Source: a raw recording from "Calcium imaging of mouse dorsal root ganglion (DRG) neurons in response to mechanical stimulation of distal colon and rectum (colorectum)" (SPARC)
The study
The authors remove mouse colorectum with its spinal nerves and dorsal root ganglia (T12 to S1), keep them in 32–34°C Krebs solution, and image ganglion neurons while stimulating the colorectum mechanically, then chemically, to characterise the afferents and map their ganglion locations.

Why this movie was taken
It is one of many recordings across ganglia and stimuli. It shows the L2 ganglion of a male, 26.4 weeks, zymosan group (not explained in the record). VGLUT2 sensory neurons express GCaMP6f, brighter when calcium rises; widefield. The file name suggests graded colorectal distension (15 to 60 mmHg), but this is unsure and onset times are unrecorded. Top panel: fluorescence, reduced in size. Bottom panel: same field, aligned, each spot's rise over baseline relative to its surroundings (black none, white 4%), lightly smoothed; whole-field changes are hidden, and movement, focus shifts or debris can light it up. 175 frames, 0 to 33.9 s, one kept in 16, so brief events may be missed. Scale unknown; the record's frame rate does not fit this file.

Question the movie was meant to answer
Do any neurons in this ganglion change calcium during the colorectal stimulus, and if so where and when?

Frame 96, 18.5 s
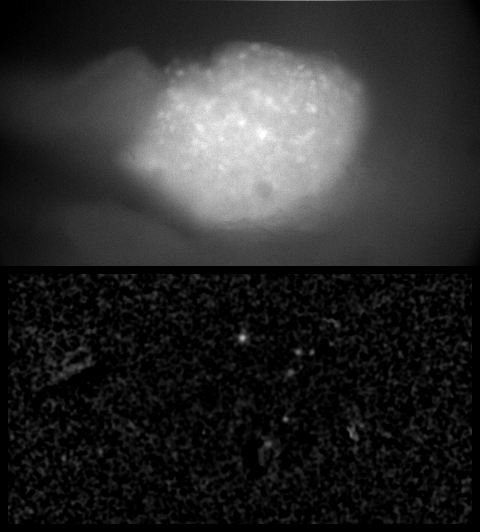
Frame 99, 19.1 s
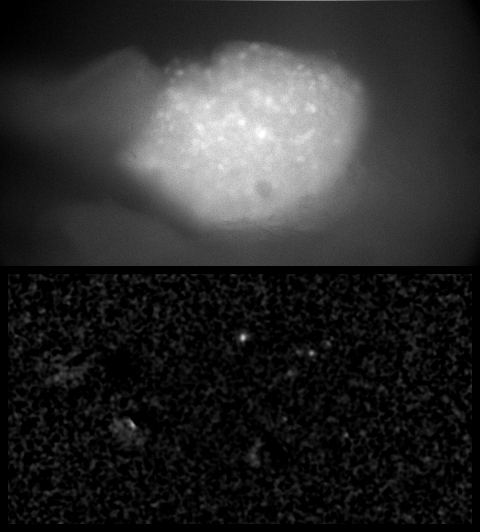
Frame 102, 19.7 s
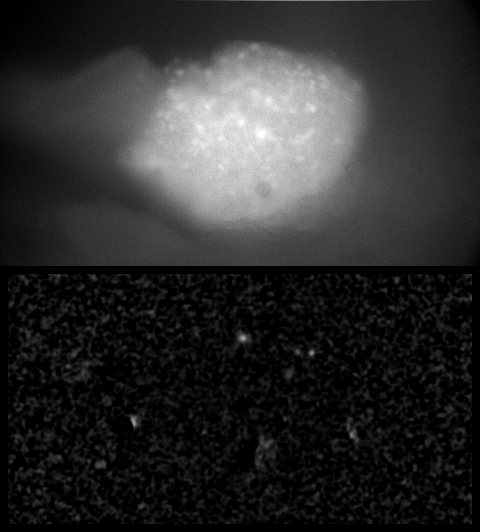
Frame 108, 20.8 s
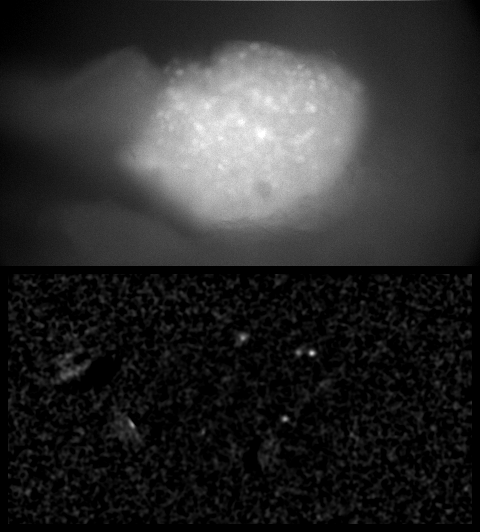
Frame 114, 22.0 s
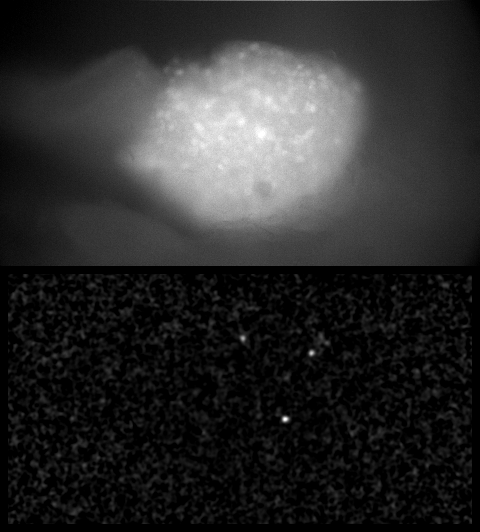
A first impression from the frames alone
The upper-middle neuron gains calcium around step releases and loses it during holds, so one cell may follow the steps in antiphase. The summary says no neuron follows the displacement steps, but this cell's slow changes line up with them in reverse. The frames show it absent or barely visible until about 16.8 s, then rising through the gap between holds (17.3, 18.3, 18.5 s). It peaks near 18.9 s as the next hold begins and declines through that hold (19.7 to 22.2 s). It recovers around the next release (24.2, 24.7, 25.1 s), declines through the last hold (26.1, 27.1, 28.1 s, lost by 30.0 s) and returns weakly at 32.9 s. The inferred meaning is an afferent driven by release, by gut contraction after distension, or silenced while the wall is stretched. Two or three cycles could align by chance. The spot also softens at 19.7 s, so defocus in the held position could dim it, although defocus should give abrupt steps rather than declines lasting seconds. The first rise also starts slightly before the 17.2 s release.

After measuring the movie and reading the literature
One neuron brightens between gut stretches, cause unsettled
One sensory neuron in this ganglion, in one recording, really does gain calcium around the pauses between gut stretches and lose some during them, but with only three cycles, an uneven match and no repeat we cannot tell a true link from slow ongoing activity that happened to line up.

Does one neuron in the L2 ganglion gain calcium when the gut is released and lose it when stretched? What is missing comes first: there is no repeat with irregular steps at this focal plane, no pressure or gut record, no unstimulated control and no proof that the cell serves the colon. The cause is therefore untested.

The neuron is real. Its raw brightness rises 3.4% over its surroundings, and points 12 pixels away do not follow. Motion simulated from the measured displacement gives at most 0.53%, and static-feature contrast only drifts downward.

Tissue displacement marks three holds, 12.4-17.2, 19.0-23.7 and 25.4-30.3 s, close to the authors' 5-s steps. In unsmoothed data the cell sits near 0.9% late in hold 1, jumps to 2.2% after release and reaches 3.1% before the next hold. It falls in hold 2 to about 2.3-2.5%, edges up to 2.7% in gap 2, drops to 0.6% in hold 3 and recovers slowly to 1.6%. One of seven active cells shows this, in one trial.

Two tests favour a link: a slope comparison corrected over seven cells (p 0.028 one-sided, 0.05 two-sided) and a fit to the holds (r = -0.81; p about 0.007 over seven cells), both in a check. These go against my leaning and I have raised the probability of the claim accordingly. But both were chosen after seeing the trace, the fit needs the slow trend removed, and raw level does not differ between gaps and holds. The cycles are uneven: a large gain at the first release, little at the second, a late one at the third. Full silencing by stretch is unlikely, because about three quarters of the signal outlasts hold 2, where a 1-2 s decay would leave under a tenth.

Nothing repeats it. The position is silent in three other L2 movies, which may be other planes or shear, and 0 of 23 chosen cells in three distension movies are in antiphase by the same test, while it detects step-followers in 5 of 9 L6 cells.

Slow activity unrelated to the steps is common in L2: 10 of 11 active cells in its two distension movies show no step relation, and cells in the shear movies fluctuate over seconds too, though shear may drive those. Ongoing activity is known in inflamed animals. I put coincidence at about 50% and some genuine link to stretch, release or contraction at about 40%, of which 25% is neural reduction by stretch or response to release and 15% contraction. The source papers, as far as read, describe only excited classes.

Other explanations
1. Firing reduced in part by wall stretch (about 15%). For: falls begin at two step onsets; antiphase fit. Against: about three quarters of the signal remains at the end of hold 2, when full silence with a 1-2 s decay would leave 0.03-0.30%, so complete silencing is unlikely.

2. Firing driven by release (about 10%). For: 0.87 to 2.19% at release 1. Against: small change at release 2; main recovery 2 s or more after release 3; signal stays high through hold 2.

3. Gut contraction or slow wall tone after distension (about 15%). For: would give loose timing; the paper's Krebs recipe lists no nifedipine, so contraction is not excluded. Against: no gut record; untested.

4. Movement or defocus as sole cause (about 5%). For: tissue shifts at each step, and static bright features in L6 dim abruptly in later holds. Against: static-feature contrast and neighbours do not cycle, motion simulation gives at most 0.53%, no bright resting soma. The low frame at 19.7 s may be noise or brief movement; a small step-edge contribution is possible.

5. Delayed response to stretch itself (about 5%). Against: lowest late in the hold with the largest displacement.

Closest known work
Nearest for the leading reading: PMC11017743 (opened in passages): spontaneous calcium transients in L4 DRG neurons of mice with inflammatory pain, 91.9% blocked by lidocaine, 31.5% of neurons active against 10.2% in controls. Same: ongoing activity in DRG somata. Differs: in vivo, skin or joint inflammation, GCaMP6s, no gut stimulus.

Nearest for the preparation: PMC7991386 (opened in parts): same lab, reporter and 5-s steps; cells excited by distension or shear; no antiphase class seen.

PMC6513768 (opened in passages): 791 lumbosacral colorectal afferents, same four classes; L5-S1, no off or inhibited class seen.

PMC3791392 (opened in passages): maintained stretch of mouse colon evokes ongoing calcium discharge in afferent endings, the usual sign.

PMC4983075 (opened in passages): bladder afferents show pressure hysteresis, and it cites fibres that decrease or plateau at high pressure; other organ, no rise in release gaps.

PMC6288476 (abstract only): review of diverse colorectal afferents.

Left as new if real: a colorectal DRG soma with calcium in antiphase to distension. That is one cell in one trial, unproven.

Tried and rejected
- Registration: intensity-based version under-corrected; second had a sign error. Gradient version reproduces the supplied panel.
- Onset 2 s before release: seen in smoothed traces, weak in unsmoothed data (about 0.5+/-0.3%). Withdrawn as strong evidence against the claim.
- My first estimate that the corrected p was 0.06-0.11 was too cautious; the computed family-wise value is 0.028 one-sided, 0.05 two-sided.
- Processing: the movie keeps one frame in 16 and is reduced in size; my traces use 0.3 s temporal smoothing. Smoothing blurs onsets by a few tenths of a second, which is why unsmoothed bins were checked; subsampling could miss single spikes but should not create multi-second trends (inference). Background-relative display is not the cause: the raw soma shows the same shape while its ring does not.
- Defocus: 88 static features, 15 near the cell; near ones noisy, no matching cycle (gap 1 0.988, hold 2 0.987, gap 2 0.993, hold 3 0.977; the small gap 2 to hold 3 fall goes the same way as the cell).
- Second release cell (124,210): not significant (slope p 0.24; kernel p_neg 0.16). (86,298) has p_neg 0.09.
- Positive control: kernel test finds step-followers in L6, 5 of 9 chosen cells at p<0.05, and 2 of 10 in T13. The slope statistic is a weak detector of these; by that slope test two cells elsewhere reach one-sided p 0.029 and 0.049 in the antiphase direction.
- Searches for off or inhibited gut afferents: no direct match in ten or fewer searches of open titles and abstracts.

